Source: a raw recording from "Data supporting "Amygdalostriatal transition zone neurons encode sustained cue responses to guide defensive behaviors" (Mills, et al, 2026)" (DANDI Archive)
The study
The authors image calcium in Drd1a- or Drd2-expressing neurons of the amygdalostriatal transition zone (ASt), between the amygdala and the tail of the striatum, in freely moving mice. They ask how these neurons represent threat and reward cues and how this relates to defensive behaviour.

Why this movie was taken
It is one of many single-trial recordings, not chosen for what it shows. Male Drd1a-Cre mouse K033, trained on one tone paired with reward and one with shock; imaged trial 4 of 30, shock tone. One-photon head-mounted Miniscope; the calcium indicator (not named) brightens when a neuron is active. Left: fluorescence, mostly out-of-focus glow. Right: local change from each pixel's baseline (30th percentile of this clip), smoothed, diffuse background subtracted; active cells are bright spots, paired light and dark edges are residual motion. Motion-corrected by the authors; 3 raw frames averaged per frame, about 0.2 s apart, 0 to 28.07 s. Tone starts at 8.8 s (nominally 10 s); shock delivery is not logged; no reward-port entry detected. Tracked body speed is highest at about 15 to 20 s. Scale not recorded; view may be rotated or mirrored.

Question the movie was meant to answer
Does activity of Drd1a-expressing ASt neurons change around a shock-predicting tone and, if so, in which cells, when and for how long?

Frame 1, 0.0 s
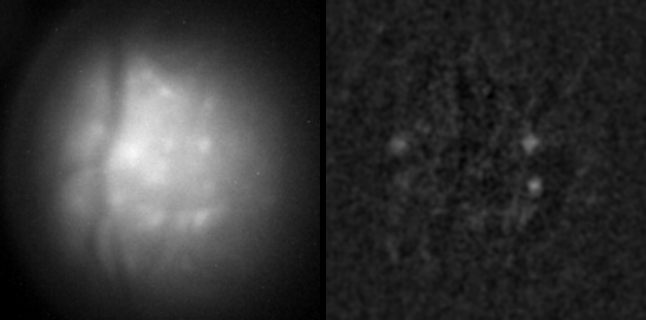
The population here is Drd1a-expressing neurons of the amygdalostriatal transition zone. From work elsewhere in striatum, such cells are mostly GABAergic projection neurons with a hyperpolarised resting potential, so they stay quiet until convergent excitatory input drives them to fire. In this region that input includes auditory and other sensory cortex, thalamus and amygdala, while dopamine acting on D1 receptors tends to raise excitability and favour strengthening of active synapses. Spiking opens voltage-gated calcium channels, and the indicator reports the resulting calcium, which outlasts the spikes. The trial asks whether a shock-predicting tone recruits these cells, and whether any response follows the sound, the expected shock or the animal's movement.

The tone is still almost 9 s away, and activity is sparse. Three compact, soma-like spots stand modestly above baseline: two neighbours on one side of the dark band, probably a blood vessel, and a third, more diffuse and probably deeper, across it. They are probably spontaneously active or carrying calcium from firing just before the clip. Most of the remaining field is near baseline, although steadily active cells would be hidden by this measure. The broad glow mixes out-of-focus neurons and neuropil, so it does not show which cells are firing.

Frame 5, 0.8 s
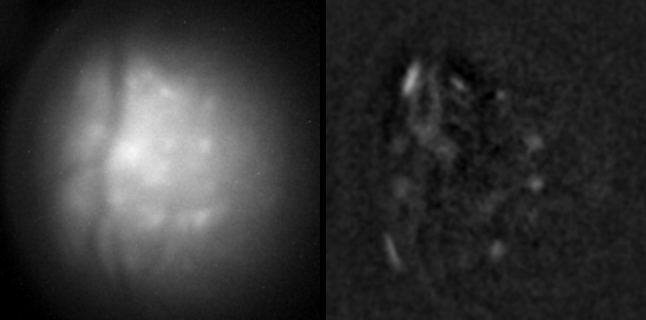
A few Drd1a neurons have probably fired brief spontaneous bursts, while the cells active at the start are losing calcium. One newcomer is a compact, soma-sized spot on the same side of the vessel as the original pair but well away from them. It is absent at 0.4 s, peaks at 0.6 s and is already fading at 0.8 s, as expected when a short burst opens calcium channels faster than pumps and buffers can clear the ion. The cell across the vessel falls to about half and one of the pair dims, consistent with calcium clearance after firing stops, while the other member holds up better.

The strongest new signal is elongated and lies across the vessel: it is near baseline at 0.4 s and large by 0.8 s. A thinner streak farther along that side rose by 0.2 s and is already fading. Neither has an equally strong dark partner and the tissue is nearly still, so an obliquely placed neuron or process filling with calcium is likelier than displacement. With the tone still 8 s away, this asynchronous turnover is background activity.

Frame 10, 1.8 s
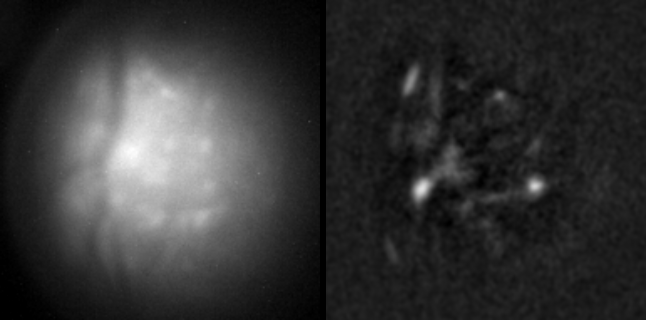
Two widely separated Drd1a neurons have probably fired bursts within about 0.2 s of each other. One is the longer-lasting member of the original pair: its soma had dimmed to about half by 1.4 s, then more than doubles in brightness between 1.6 and 1.8 s. The other sits at the vessel's edge and was silent; it is already more than halfway up at 1.6 s, when its distant partner has barely started. Both are compact, stand out in the raw fluorescence and have no matching dark edge, and the tissue hardly moves, so calcium entry during clustered spikes explains them better than displacement. A shared excitatory input could lift both cells out of their hyperpolarised state, but one coincidence does not show that.

A diffuse patch and a thin streak appear with them and could be out-of-focus neuropil or processes, or a slight shift. The burst-like newcomer fades to near baseline, and the other pair member is also largely lost. A weaker spot farther off rose earlier, by 0.8 to 1.4 s, and persists. With the tone still 7 s away, none of this is cue-evoked.

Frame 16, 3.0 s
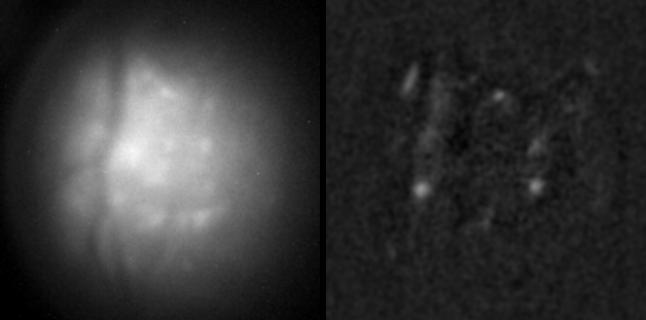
Two Drd1a neurons have probably stopped their burst and are now clearing calcium. Both somata peak at about 1.8 s, then dim gradually to roughly half by 3.0 s, with no second rise. This asymmetry, a rise within about 0.4 s and a fall lasting over a second, fits rapid entry through voltage-gated channels followed by slower pumping, buffering and release of calcium from the indicator.

The diffuse patch and thin streak are almost gone by 2.6 s, yet the spot at the vessel's edge remains compact and decays much like its distant partner, each with a time constant a little over 1 s, which strengthens its identity as a neuron. The two cells may have shared an excitatory input, though one coincidence cannot show that.

The weaker, earlier-rising spot changes little, suggesting continued low-rate firing or slow clearance. The elongated signal across the vessel declines smoothly as well, as slow calcium clearance would. No broader recruitment follows, so this remains sparse pre-tone activity.

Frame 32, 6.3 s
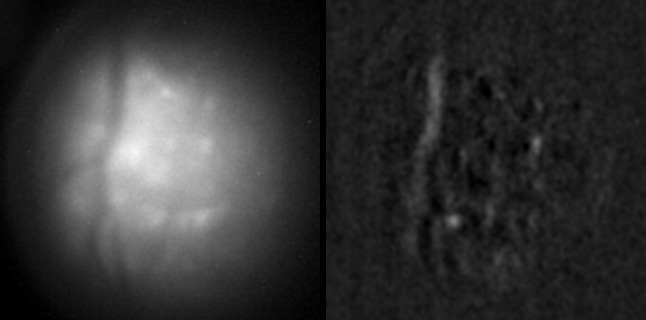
The two Drd1a neurons that burst together have now returned close to baseline. Both somata dim steadily, the vessel-edge cell fading into the vessel margin by about 5.3 s while its distant partner lingers faintly until 5.7 s. Neither fires a visible second burst, so pumps and buffers probably restored resting calcium unopposed. The weaker, earlier-rising cell also fades by 4.6 s.

Another neuron has fired a brief burst: a compact soma on the same side of the vessel as the distant cell jumps in brightness at 5.9 s, holds to 6.1 s and by 6.3 s has already lost about a third of its signal. A faint neighbour of the distant cell, the other member of the original pair, persists and brightens slightly, but its elongated shape makes activity less certain.

The vessel itself brightens along its length from 4.6 s. Less blood absorbing light, perhaps from narrowing, or a slight shift could explain this better than neuronal firing; the scattered dark patches at 6.3 s favour movement. With the tone 2.5 s away, this remains sparse, cue-independent turnover.

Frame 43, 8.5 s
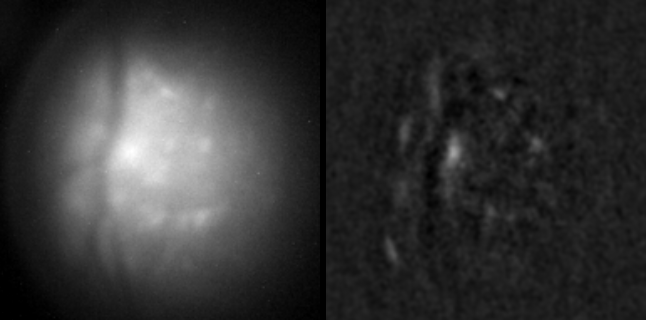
A Drd1a neuron, or a tight cluster, beside the vessel has probably started firing just before the tone. A diffuse brightening there at 8.1 s becomes a strong focus by 8.5 s and also shows in the raw fluorescence, as expected if spikes quickly admit calcium. The focus is elongated, with a dark flank, while the vessel's brightening weakens, so displacement may add to it. Because it precedes the logged tone onset by about 0.3 s or more, it is unlikely to be cue-evoked, and its decay will overlap any early response.

The neuron that burst at 5.9 s fades by 7.1 s, consistent with only a few spikes. A weaker central spot rises at 7.7 s and is nearly gone by 8.5 s, probably another brief burst. The elongated neighbour I doubted looks compact at 7.1 to 7.3 s and persists, so it is more likely a neuron firing at a low rate. A thin streak across the vessel rises within about 0.4 s from 7.3 s and then fades slowly, repeating what it did in the first second of the recording, so a neuronal process or an obliquely placed cell is likelier than a tissue edge.

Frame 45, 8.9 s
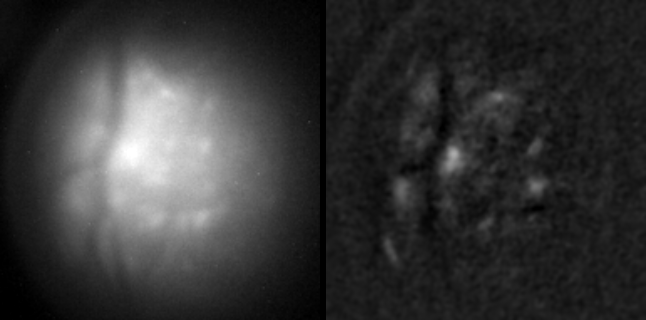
The Drd1a population probably responds at the start of the tone. In the first frame after onset, 8.9 s, the glow from out-of-focus cells and neuropil rises by about 3%, the largest one-frame rise so far and several times the usual fluctuation. The rise is uneven, about twice as strong in some parts of the field as in others, which fits calcium entry better than a change in illumination. The mouse is barely moving and the tissue shifts by only a small fraction of a soma, so running cannot explain it, although a small head movement is not excluded.

One neuron stands out. The distant partner in the 1.6 s pair, near baseline at 8.7 s, jumps within that one frame, as expected if fast auditory input reaches this region and drives a few spikes. The faint trace of it at 8.7 s comes from averaging neighbouring frames, not from earlier firing.

The focus beside the vessel was already bright before the tone and does not jump further, as expected for calcium outlasting a burst. A patch across the vessel also began before the tone. Those two are not cue-evoked.

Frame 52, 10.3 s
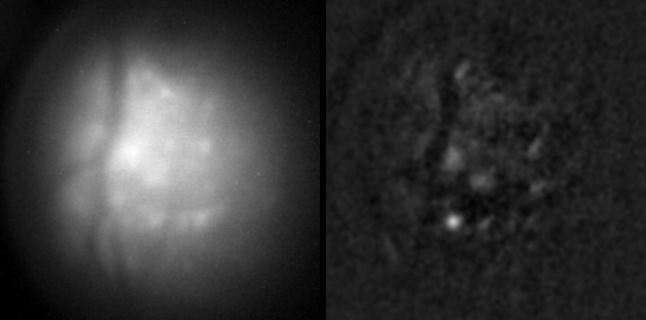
The response to tone onset is fading across the field, while one Drd1a neuron fires a separate burst about a second into the tone. The field-wide glow peaks at 9.1 s and falls to about half by 9.5 s, and the cell that jumped at onset declines to under half by 10.3 s, as expected for a transient onset response. In threat-conditioned mice, direct-pathway cells of the neighbouring tail of the striatum likewise peak in the first 2 s of a tone [PMC12139847].

The bursting neuron is the one that fired at 5.9 s. Its round, compact soma is at baseline at 9.7 s, clear at 9.9 s and maximal by 10.1 s. That delay is long for a direct auditory response, and its similar pre-tone burst leaves chance as a real possibility, alongside slower build-up of cortical, thalamic or amygdala input. The diffuse central cell that flared at 7.7 s rises again, more weakly, at 10.1 s.

The pre-tone focus beside the vessel and the patch across it fade as calcium is cleared. Individually resolved recruitment during the tone so far remains sparse.

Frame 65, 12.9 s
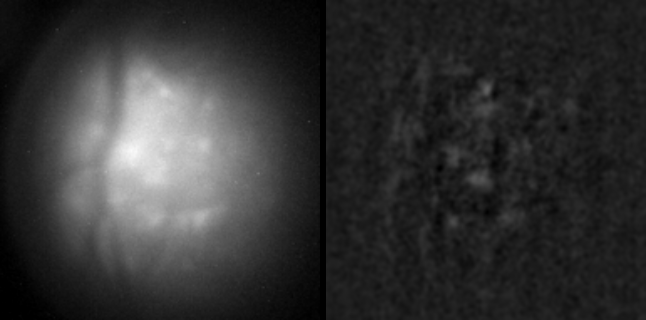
The onset response has ended, and the Drd1a neuron that burst about a second into the tone is clearing its calcium although the tone should still be playing. The field-wide glow reaches its pre-tone level by about 11.7 s. The burst soma falls to about half by 10.9 s and then lingers at a low level with a small bump near 12.7 s, perhaps a few more spikes. The cell that jumped at tone onset declines more slowly, still visible at about 11.9 s, so it may keep firing at a low rate.

Other cells take turns. A soma far from the vessel flickers up at 11.1 s and weakens by 11.7 s. From about 12.1 s another soma, at the edge of a broad, weak brightening, becomes visible and stays dim to 12.9 s; the broad signal is probably deep cells or neuropil. The diffuse central cell is rising once more at 12.9 s, probably a third event at the same site, though a dark flank leaves displacement possible. The mouse is almost motionless, so these events are not driven by running. Four seconds into the tone, sustained population recruitment is not evident.

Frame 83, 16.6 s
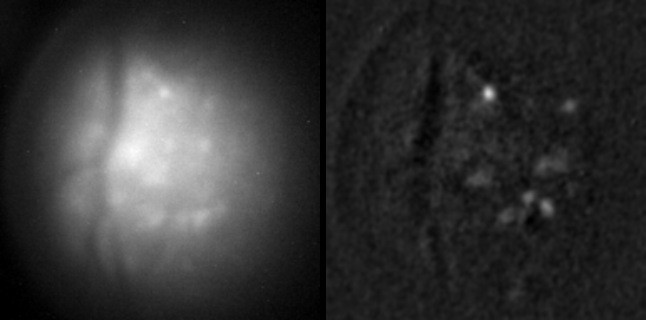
Several individual Drd1a neurons are now active together, more than at any earlier moment of the tone. Activity builds in steps. A cell far from the vessel strengthens at 14.3 s, and the soma that had become visible at about 12 s keeps brightening, both while the mouse is still almost motionless, so running did not start this. A soma in a separate, lower group appears by 15.1 to 15.3 s, around when running begins, joined by a close neighbour at 16.0 s and a weaker third at 16.6 s. Movement, arousal or expectation of shock could drive the later cells as plausibly as the sound.

This staggered onset suggests cells reaching threshold separately rather than in one synchronous volley, and the glow shows no jump like that at tone onset. The brightest soma was an elongated spot with a dark flank, but becomes round and intense from 16.0 to 16.6 s as that flank disappears, so a real burst is likely. The central diffuse cell persists throughout.

The vessel darkens slightly and a rim appears at the field edge, so a small tissue shift probably still distorts some signals, especially beside the lower group's dark patch.

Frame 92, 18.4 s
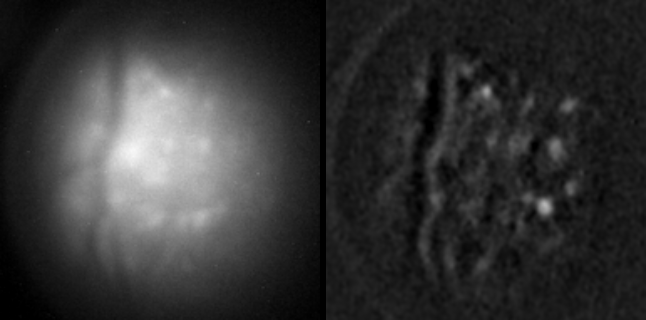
The Drd1a neurons stay active about 8 to 9.6 s after tone onset, while the mouse runs, but the set is turning over rather than growing. The brightest soma stays near peak until 17.2 s, then loses about half its signal by 18.4 s, as expected when firing slows and pumps clear calcium. A neighbouring pair on the far side from the vessel fires in sequence: one cell flares by 16.8 to 17.0 s and fades, and a separate soma beside it rises at 17.6 to 17.8 s, so it is newly firing.

The lower group behaves the same way. One soma declines from 17.2 s, while its close neighbour fires a fresh burst at 17.8 to 18.0 s and then begins to clear. Such alternation between neighbours argues against a common focus change and for separate recruitment of individual cells.

The field-wide glow stays flat through this running, so locomotion alone does not produce a broad population signal here. The sudden sharpening of the vessel edges and lower group at 18.4 s is an effect of averaging neighbouring frames; the raw fluorescence does not change between 18.2 and 18.4 s. Movement, expected shock and cue remain inseparable for these cells.

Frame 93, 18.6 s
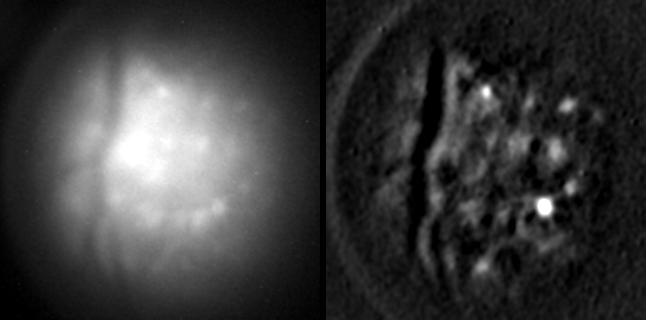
The Drd1a population is driven by a sudden, shared excitatory input about 9.8 s after tone onset. Within 0.2 s the glow rises by about 11% across almost the whole field, some three times the tone-onset response, as expected if many out-of-focus somata and their neuropil admit calcium together. One soma in the lower group responds far more than its neighbours, rising roughly ninefold to the strongest signal of the trial.

Several other somata jump in the same frame: the far cell, another near the field's edge, the cell near the vessel's upper end, one of the neighbouring pair, and one at the bottom of the field that had been silent. Each more than doubles, so this is a volley through many cells.

The tissue shifts by a small fraction of a soma, too little to create such signals, and running for the preceding 3 s produced no jump. Shock delivery near the tone's nominal end would fit, and neighbouring ventral tail-striatal Drd1a neurons respond to footshock [PMC9897731], but shock is not logged here and a sudden dash belongs to the same moments. The vessel's darkening reflects this shift and the brighter surroundings, since its dark band does not widen.

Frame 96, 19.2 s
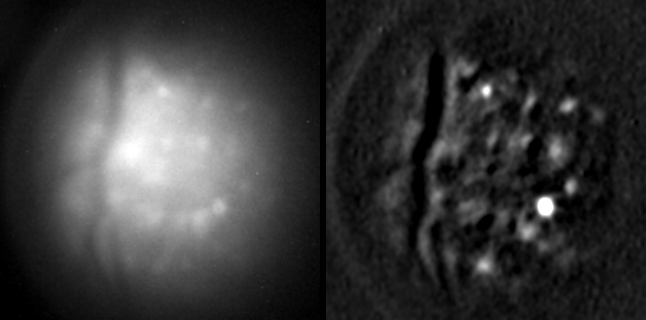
The shared drive to the Drd1a neurons was brief, and most cells are already clearing calcium. The field-wide glow peaks at 18.6 to 18.8 s and has lost about half its rise by 19.2 s. The strongest soma of the lower group peaks at 18.8 s and has fallen by about a tenth by 19.2 s; its bright footprint hides this because it exceeds the display range. The other recruited somata peak at about the same time and lose between a fifth and a third over the next 0.4 s. Fast entry followed by pumping and buffering fits all of them, with no need for continued spiking.

A weaker neighbour just below the strongest soma behaves differently: it condenses from a diffuse arc at 18.6 s into a compact spot by 19.0 to 19.2 s and is still rising. It is probably a second neuron recruited later or firing for longer, perhaps by the same input.

The glow falls faster than somatic calcium, and the field-edge rim fades with it. Quicker clearance in thin neuropil processes could explain that, with some contribution from movement or illumination. Shock remains unconfirmed.

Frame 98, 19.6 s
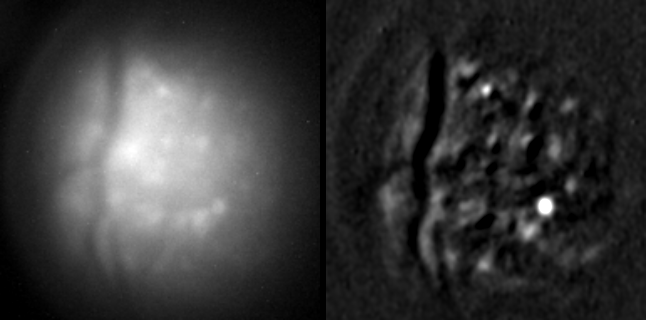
The Drd1a neurons are settling out of the shared excitation together. The strongly driven soma, round and in place, has now lost about a third of its peak signal, although it still exceeds the display range, so it is clearing calcium rather than holding it. Its weaker neighbour just below is the exception: it reaches its own maximum at 19.4 to 19.6 s, about 0.7 s after the others, fitting later or longer firing.

Two cells on the side far from the vessel, one at the bottom of the field and the one near the vessel's upper end, are all well below their peaks, most of them at or near half by 19.6 s. That pace matches calcium clearance in the earlier bursts, so reduced firing is a sufficient explanation, although a slight softening of outlines leaves room for some defocus. The field-wide glow now declines more slowly, at about a third of its peak rise.

Across the vessel, a diffuse patch strengthens, and a faint streak appears at the opposite margin. Deep cells or neuropil are possible, but simultaneous changes at both margins favour tissue shift over new recruitment.

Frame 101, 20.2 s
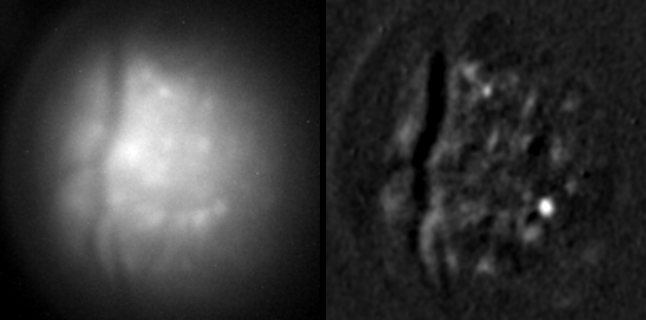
The strongly driven Drd1a neuron is well into calcium clearance about 1.6 s after its abrupt rise. Its soma stays in place and its signal passes half of peak at about 20.0 s, reaching about 40% by 20.2 s; the bright core on display shrinks accordingly. This fast rise and a fall with a time constant of roughly 1.6 s resemble the earlier bursting cells, with pumps and buffers outpacing calcium entry. Its weaker neighbour, having peaked later, now falls to less than half in about 0.6 s and becomes diffuse, consistent with an end to its own later firing.

Elsewhere, the cell near the vessel's upper end and those far from the vessel fade gradually in parallel, as expected if the shared input has ended. Many dark flanks fade too, so relaxing tissue displacement probably accounts for part of the loss. The field-wide glow is still somewhat raised. A diffuse patch across the vessel at its bend strengthens by 20.0 s, while the one below it weakens; deep neuropil is possible, but shifting tissue is as likely. No new soma is clearly recruited.

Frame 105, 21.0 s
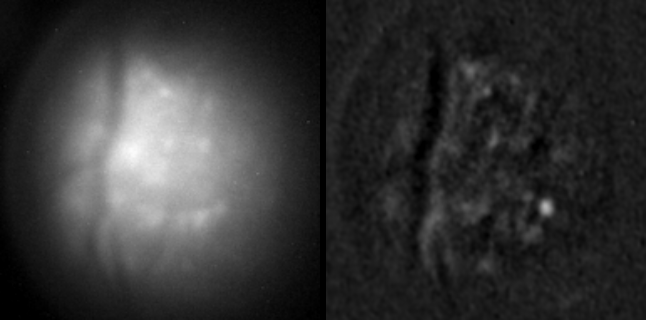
The strongly driven Drd1a neuron is now clearing calcium with no sign of renewed firing, and the population around it is returning toward its sparse background. Its soma stays round and in place while dimming at every step from 20.2 to 21.0 s, losing its saturated core. Smooth decay over a second or more, after a rise within about 0.2 s, fits pumps and buffers removing what one dense burst admitted.

A small spot next to it, on the side toward the vessel, strengthens from 20.4 to 20.6 s, holds to 20.8 s and is nearly gone by 21.0 s. A neighbour may have fired a few spikes, but that last drop is fast for clearance, so a focus change is possible.

The cell near the vessel's upper end also fades. The vessel's darkness and the patches across it weaken together, so the tissue is probably settling back as running subsides, which favours displacement over deep neuropil for those patches.

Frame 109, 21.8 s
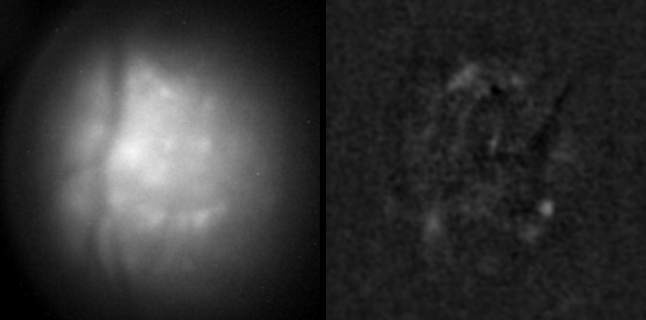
The strongly driven Drd1a neuron is still clearing calcium about 3 s after its abrupt rise, and it is now nearly alone above the background. Its soma dims gradually from 21.0 to 21.8 s, round and in place, to about an eighth of its peak, with no second rise. Pumps and buffers are probably working against little new spiking, although a few continuing spikes could slow the fall.

The field-wide glow is back at its earlier level by about 21.2 s, so the shared excitation has run its course. The vessel's darkening disappears over the same 0.8 s, most of it by 21.6 s, and the bright margin along it fades too. The tissue has probably returned towards its resting position as running eases; the vessel's dark band keeps its width, so a change in calibre is not supported. Because the soma declines smoothly through this shift, its signal is mainly calcium rather than displacement.

The weaker neighbour below it stays faint and diffuse. Near the vessel's upper end, a patch is just beginning to brighten at 21.8 s, too weakly to tell whether it is a neuron or another small shift.

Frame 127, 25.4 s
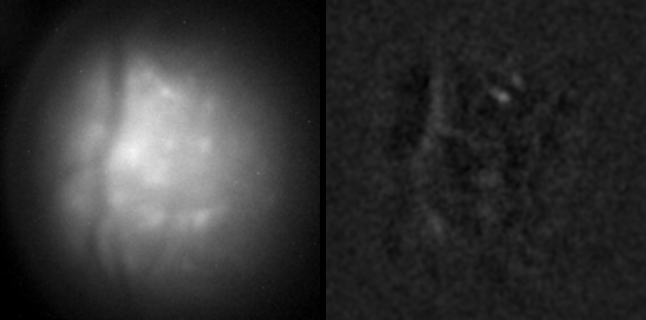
The Drd1a population has returned to sparse, asynchronous activity, and the strongly driven neuron has finished clearing its calcium. Its soma declines smoothly, is only a trace at 23.0 s and is lost by 23.6 s, about 5 s after its abrupt rise, with no second burst.

Other cells fire separately. The patch near the vessel's upper end brightens abruptly at 22.0 s, then decays to about a third by 22.8 s. It is elongated and a small shift coincides, but it has no equally strong dark partner and follows the fast rise and slow fall of the other cells, so a burst in one neuron is likelier. The diffuse central cell, active several times before, flares again at 24.0 s and mostly fades by 24.8 s. Beside a small, persistently compact soma far from the vessel, a spot rises sharply at 25.0 s and is a bright focus at 25.4 s, without measurable tissue movement. It lies at or very near the weaker cell that rose at about 1 s, so it is probably that neuron firing again.

These scattered events, 13 to 17 s after tone onset, resemble the pre-tone background. No shared recruitment returns.

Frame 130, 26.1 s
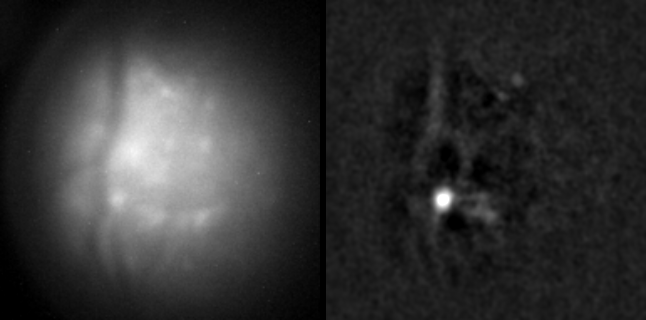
A Drd1a neuron beside the vessel has fired a dense burst, about 17 s after tone onset and well after the fastest running. Its soma is absent at 25.6 s, just detectable at 25.8 s and saturated by 26.1 s, when it also stands out in the raw fluorescence. It stays round and in place, so rapid calcium entry explains it better than displacement; the dark patches around it may partly come from background subtraction. Such late firing argues against a direct auditory response, though an after-effect of the trial or a new movement could drive it, as could chance background input.

A weaker, elongated patch to its side away from the vessel rises in step. It could be a second recruited cell or neuropil, but displacement is also possible. Far from the vessel, the focus bright at 25.4 s has lost about a third to a half of its signal by 26.1 s, a pace that fits calcium clearance after a brief burst. Its small neighbour persists, so this is not population-wide recruitment.

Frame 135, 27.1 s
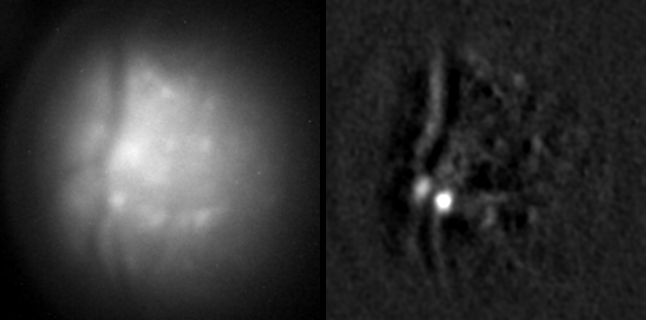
Two neighbouring Drd1a neurons, one beside the vessel and one at its edge, have fired within about a second of each other. The strongly driven soma beside the vessel, still round and in place, peaks at 26.3 s and has lost about a third of its signal by 27.1 s; its saturated footprint hides most of that decline. A rise within half a second and a slower fall again fit dense spiking followed by pumping and buffering.

A new oval spot is a trace at 26.7 s, jumps at 26.9 s and is distinct by 27.1 s. It lies exactly where the vessel-edge neuron burst at 1.6 s and reaches a similar brightness, so it is very probably that neuron firing again. The vessel brightens with a dark flank at the same time and the tissue moves slightly, which may add to the spot but is too small to explain it. Whether the two cells share an input cannot be told from one sequence.

The elongated patch beside the strongly driven soma fades and fragments by 26.9 s, so lasting co-recruitment of a third cell is unlikely.

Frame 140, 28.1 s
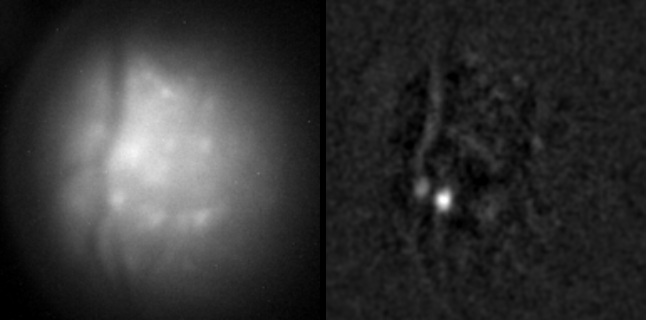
The strongly driven Drd1a neuron beside the vessel is clearing calcium, and the recording ends before it reaches baseline. Its soma stays round and in place and has fallen to about half of its peak by 28.1 s, 1.8 s later, with no second rise. Pumps and buffers are probably outpacing entry, though a few continuing spikes could slow the fall.

The vessel-edge neuron also clears, from its peak at 27.1 s to about half by 28.1 s, much as it did after its first burst. The vessel's dark flank weakens sharply by 27.5 to 27.7 s without taking the spot with it, which again favours calcium over displacement.

No wider recruitment follows. In this one trial, the population signal rose briefly at tone onset and much more strongly about 9.8 s later. Individual cells burst at scattered times before, during and after the tone, several of them more than once. The late volley coincides with fast movement and perhaps shock, so those causes cannot be separated; the onset rise came while the mouse was nearly still.

